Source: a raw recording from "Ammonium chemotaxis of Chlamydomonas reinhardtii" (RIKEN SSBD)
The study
A Petri dish assay of ammonium chemotaxis in this swimming green alga. Wild-type strains, motility, phototaxis and ammonium-transport mutants and AGG1 transgenic lines were photographed over about 24 h.

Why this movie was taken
It is one of three similar eye3-2 recordings in the record, comparing an eyespot-less mutant with CC-124 (agg1-), with and without an ammonium source. Four dishes are seen from above. Inferred from lid handwriting, so not certain: top row eye3-2 (CC-4316), bottom row CC-124; left column both blocks ammonium-free (control), right column ammonium in the top block. Every dish has an agarose block at top and bottom. Published protocol: ammonium-free liquid about 2 mm deep, 10^6 cells/ml, 21 mM NH4Cl in the source block, even white light. Green is the algae's own pigment and reflects local cell density, from movement or growth; single cells are not resolved. Frames 1, 2, 3, 5 and 9 are photos at 0.0 (setup, blocks added), 2.9, 5.1, 11.9 and 23.4 h; the others are black, no photo. About 240 µm/pixel (estimated). Dishes were cropped, centred, rescaled and tiled, so small shifts remain; exposure, tint and glare vary.

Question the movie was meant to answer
How does the distribution of green in each dish change over about 24 h, and does it differ with strain or with the presence of an ammonium block?

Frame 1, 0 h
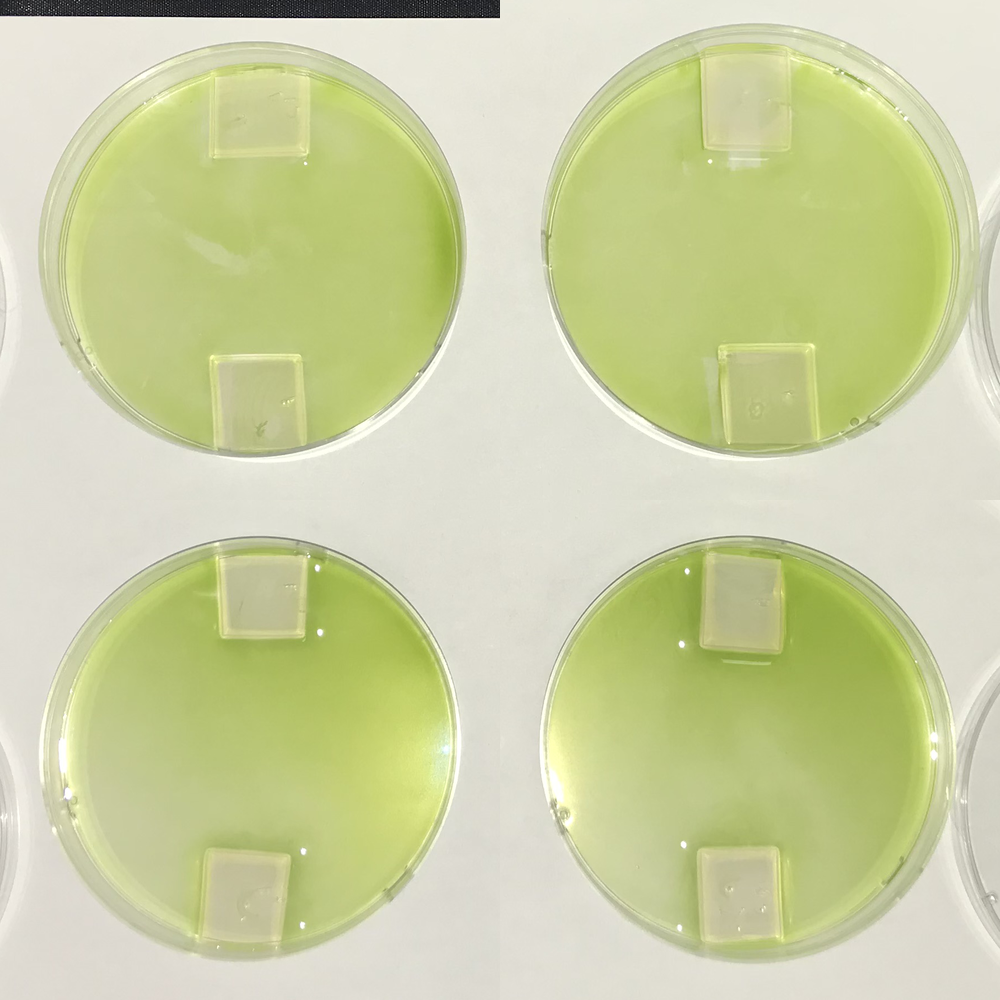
Each dish holds a shallow suspension of *Chlamydomonas*, single-celled algae that swim with two flagella and steer both by light and by chemical cues. The eyespot's carotenoid layers shade the nearby channelrhodopsin photoreceptors, so a cell that rotates as it swims can tell where light comes from. eye3-2 cells lack these layers, so their directional light sensing is disturbed, though not necessarily abolished. Ammonium is a preferred nitrogen source, and the source block should leak it into ammonium-free liquid; diffusion alone would carry it only one to two centimetres in a day. The experiment asks whether cells gather at that block, and whether they can without an eyespot.

At setup no ammonium response is evident. Chlorophyll spreads fairly evenly through the probable eye3-2 dishes, apart from a denser patch along one wall of the control, and the blocks are pale, with no build-up specific to the source block. The probable CC-124 cells already look denser toward the upper right in both dishes. Since the control shares this bias, ammonium cannot explain it; phototaxis before the photo is a plausible guess, but uneven lighting and glare could exaggerate it. Later enrichment must therefore be judged against this uneven start and against the ammonium-free blocks.

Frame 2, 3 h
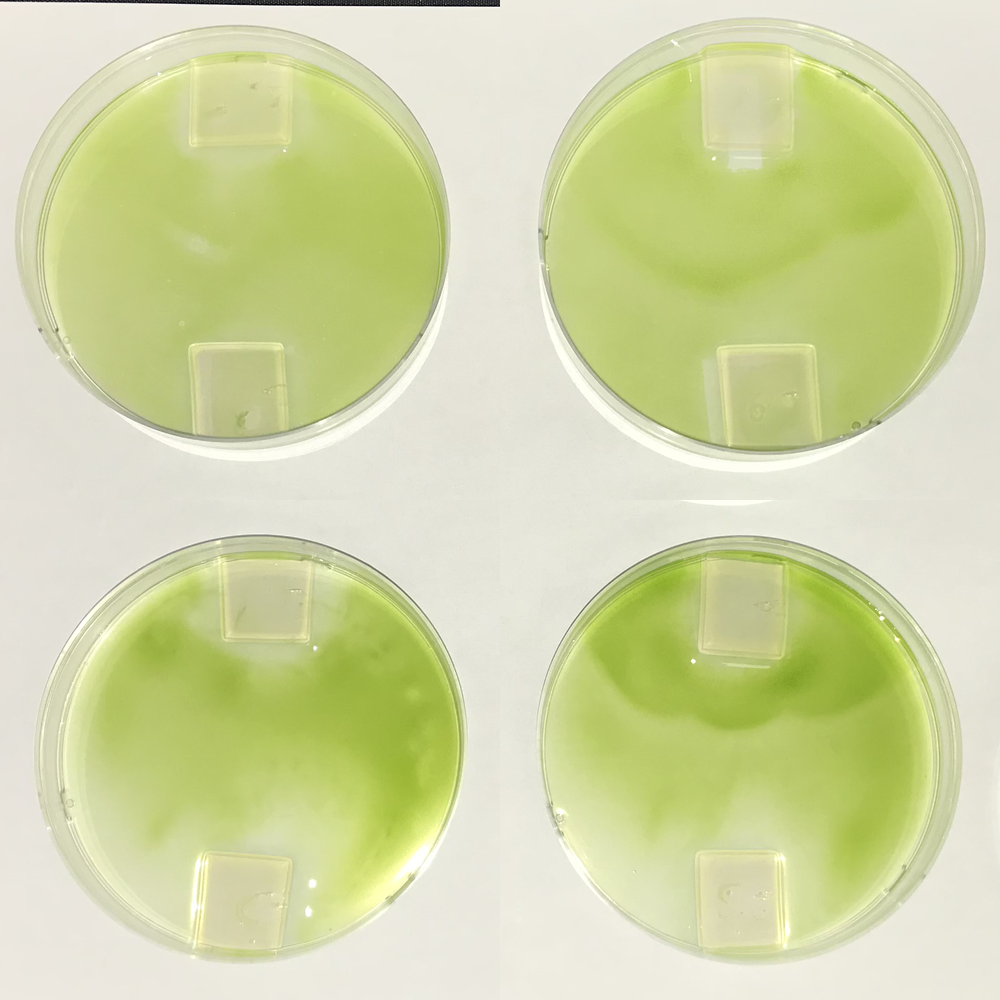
Cells in both ammonium dishes have formed a dense arc around the source block, absent from the controls and from the ammonium-free blocks. This looks like early chemotaxis. Probable CC-124 fills the area behind a sharp, scalloped front about 1.5-2 cm from the block, whereas probable eye3-2 makes a fainter band about 3 cm out. Swimming can redistribute cells this fast, while growth could add little in 3 h. If the labels are right, an eyespot is not required for the response.

The fronts lie farther out than my earlier diffusion estimate would comfortably allow. Slow flow, perhaps salt-laden liquid sinking from the block, may be spreading ammonium, unless cells detect very low levels; such flow could also sweep cells into the edge.

CC-124 also becomes patchy and thins at the lower end in both dishes, so light or convection probably contributes. Pale zones beside the upper blocks occur in controls too, so they do not show ammonium avoidance.

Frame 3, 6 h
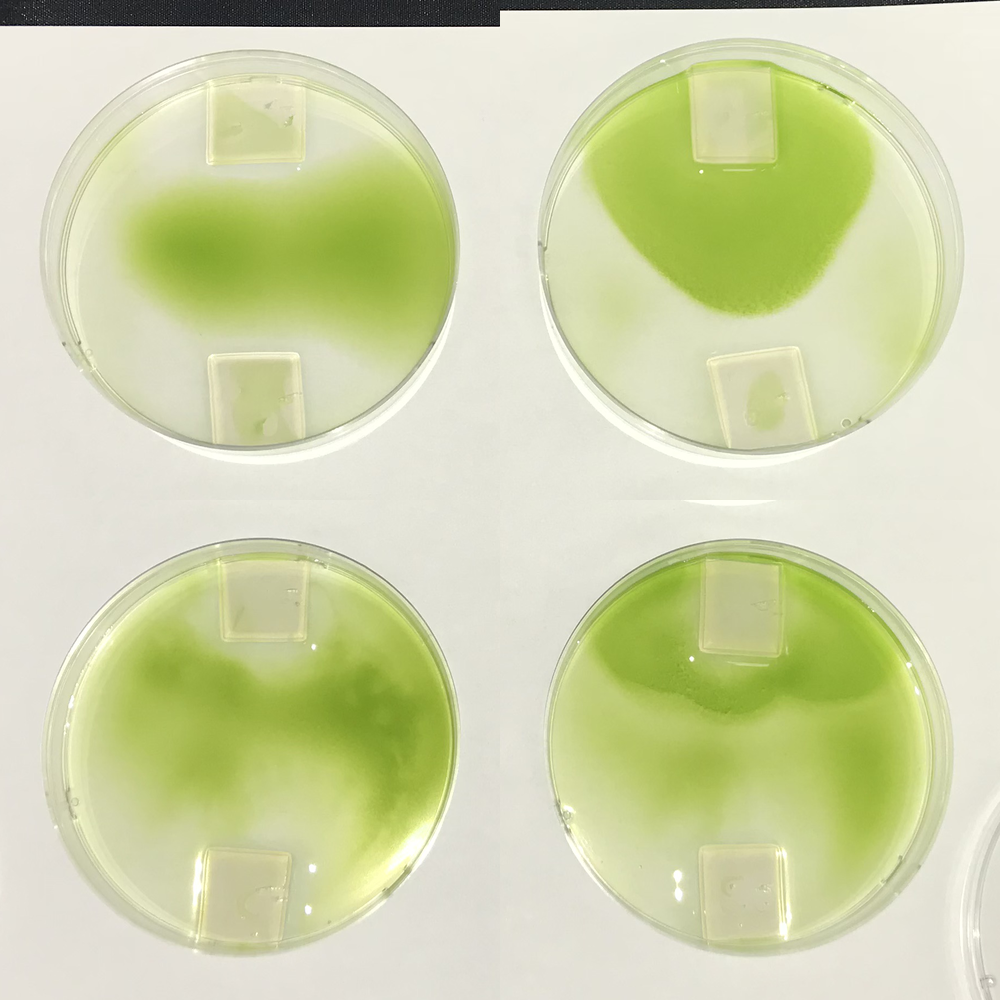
Probable eye3-2 cells have moved in bulk into the zone around the ammonium source by about 5 h, and roughly four-fifths of the pigment signal now lies there. They fill the zone up to the block and leave most of the dish nearly clear, so the faint 3 h band marked a slower start, not a weaker response. Emptying elsewhere means swimming or transport, not growth. The outermost edge has advanced only a few millimetres while the sides have drawn in, so cells are probably crossing a fairly stable boundary and staying inside. A threshold ammonium level could set that edge, perhaps with uptake by the dense cells limiting its spread. Its granular margin may reflect clumping or small convective plumes.

Gathering itself does not need ammonium: control eye3-2 cells now form a diffuse, two-lobed band between the blocks. Residual light responses, flow or avoidance of the blocks could explain this, but ammonium shifts the position and sharpens the edge.

Probable CC-124 cells keep a compact zone at the source, but its front has drawn back toward the block by about 3 mm. Uptake by the crowded cells could be pulling the ammonium boundary inward; flow is another possibility. Many cells remain in patches beyond the front that resemble their control, suggesting a competing cue, possibly phototaxis.

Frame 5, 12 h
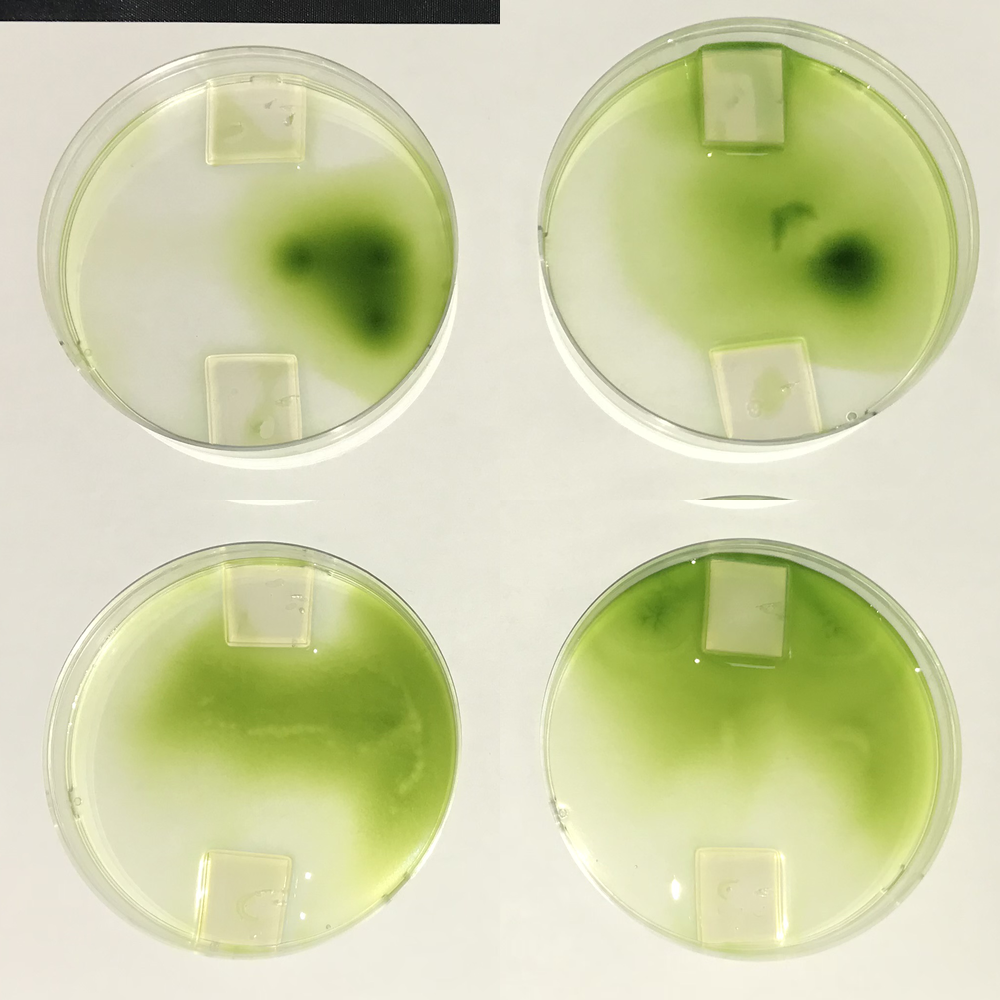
Probable eye3-2 cells have broken out of their sharply bounded zone, so the edge that looked stable at about 5 h was temporary. The area they had packed now holds only about half of the pigment signal, down from four-fifths. A dilute population reaches the ammonium-free block, a dark rim hugs the source, and a crescent and a very dense spot sit out in open liquid, the spot and its surroundings holding about a third of the signal. The source is not deserted: nearby density has not fallen. Ammonium spreading and its gradient flattening could explain the looser boundary; sated cells losing their response is another possibility.

The dense spot is probably not chemotaxis, because control eye3-2 cells have abandoned one lobe and packed into three similar foci on the same side without ammonium. Light could do this, since eyespot-less mutants can still phototax with reversed sign (PMC7619489). But CC-124 is a negatively phototactic strain (PMC8309459) and its control also leans to this side, so a shared light bias works only if both strains happen to respond with the same sign. Bioconvection or cell clumping could concentrate the foci further.

Probable CC-124 cells also lose their sharp front, but by gathering closer, not by loosening. The share of signal around the source rises from about a quarter to over a third while the far half thins, and branching dark patches form beside the block. Their control forms a broad band lacking this build-up, so ammonium still directs the cells. Local darkening alone cannot separate growth from gathering.

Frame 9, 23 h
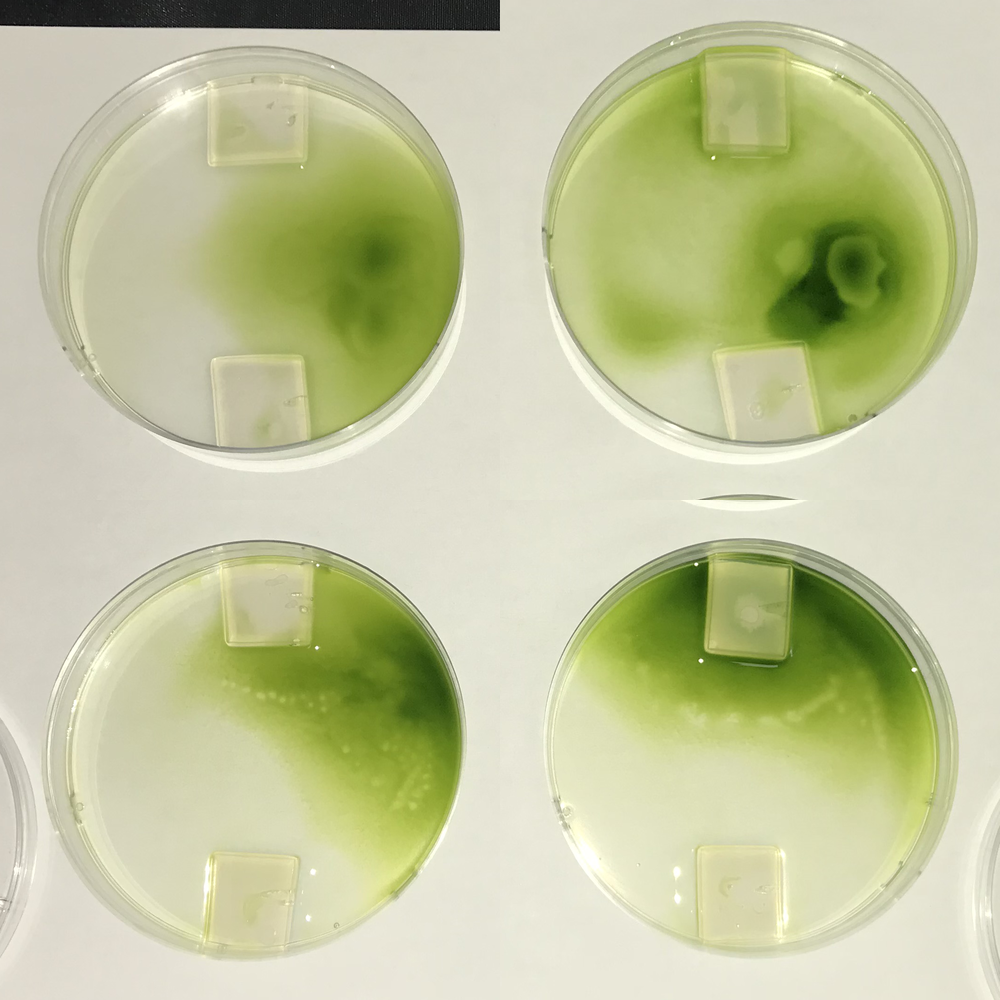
Probable CC-124 cells continue to concentrate at the ammonium source, as they have since about 5 h. Nearly half of the pigment signal now lies around the block, against over a third at 12 h. They have left the far half nearly clear, and tint across the block suggests cells above or beneath it. Control CC-124 cells instead crowd one side wall, perhaps by phototaxis, with no gain at the equivalent block. The ammonium dish shows a weaker extension on that side, so ammonium probably outweighs a shared cue.

Probable eye3-2 cells do the opposite. With ammonium they spread through most of the dish, the area around the source is no denser than the dish average, and their dense spot becomes a ringed mass with a new faint patch across the dish. The control's foci blur into a one-sided cloud. CC-124's tightening weakens the idea that a flattened gradient releases cells, unless uptake differs between dishes.

The eye3-2 dish with ammonium now carries about 1.7 times the green of its control, having started level. This could mean growth or retained chlorophyll, since nitrogen starvation reduces chlorophyll, though very dense crowds hide some pigment. Pale spots occur in both CC-124 dishes, so they are not ammonium-specific, and a pale clearing also borders the eye3-2 mass; local convection is possible.

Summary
*Chlamydomonas* cells swim with two flagella and redistribute under competing cues: here ammonium leaking from one block, probably light, and perhaps fluid flow. At 0 h no dish showed a response specific to ammonium, though the probable CC-124 cells were already uneven. By 3 h cells in both ammonium dishes had formed an arc around the source, sharper in CC-124. By about 5 h probable eye3-2 cells had packed into a sharply bounded zone holding some four-fifths of the signal and largely cleared the rest of the dish, too fast for growth to explain, while the CC-124 front drew slightly closer to its block. The responses then diverged. At 12 h eye3-2 cells had loosened, leaving a source rim and a dense off-source spot; by 23 h they were widespread around a ringed mass. CC-124 cells lost their sharp front by 12 h but kept concentrating at the source, from about a quarter of the signal at 5 h to nearly half at 23 h. Without ammonium, both strains also gathered, increasingly toward one side, so ammonium directs where cells collect but is not needed for patterning.

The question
Partly. Ammonium changes the distribution: arcs and sharply bounded zones form only around the source block (3 and 5 h), while controls form diffuse bands or patches away from it. Strain also seems to matter: eye3-2 gathers more completely by 5 h but then disperses, whereas CC-124 accumulates steadily. The two other recordings of this comparison show the same late contrast: by 24-25 h eye3-2 is no denser near the source than elsewhere, while CC-124 is two to three times denser. The sharper CC-124 arc at 3 h is not consistent among them. If the labels are right, a normal eyespot is not required for the early response, in line with normal ammonium chemotaxis in cells lacking both phototaxis receptors (PMC11621555). Strain identity rests on handwriting, and the starting bias and probable light response confound the comparison. Long gaps hide the transitions, and late darkening cannot separate movement from growth or pigment change.

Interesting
1. Probable eye3-2 cells gather at ammonium, then spread out, while CC-124 keeps gathering. Cells may become sated or the gradient may flatten; differing backgrounds could matter as much as the eyespot. The difference recurs in all three recordings, but its cause is uncertain. Ammonium measurements over time and an eyespot-rescued line would test it.

2. Probable eye3-2 cells form dense foci with and without ammonium (12 h), one later becoming ringed. Residual phototaxis, bioconvection or clumping could concentrate them. Both strains' controls crowd the same side in all three recordings, so a cue fixed in the room is likely; yet CC-124 is negatively phototactic (PMC8309459) and eyespot-less mutants can reverse their sign (PMC7619489), so light need not drive both alike. That ammonium is unnecessary is fairly certain; the mechanism is a guess. Rotating dishes relative to the light, testing darkness or non-motile cells, and microscopy of the foci would help.

3. Pale spots and streaks appear within dense CC-124 populations in both conditions at 12 and 23 h, and pale clearings also open in or beside the dense eye3-2 mass by 23 h. They could be convection cells, local death or settled clumps; confidence is low, and glare could contribute. Side-view time-lapse, tracer beads and viability staining would distinguish these.

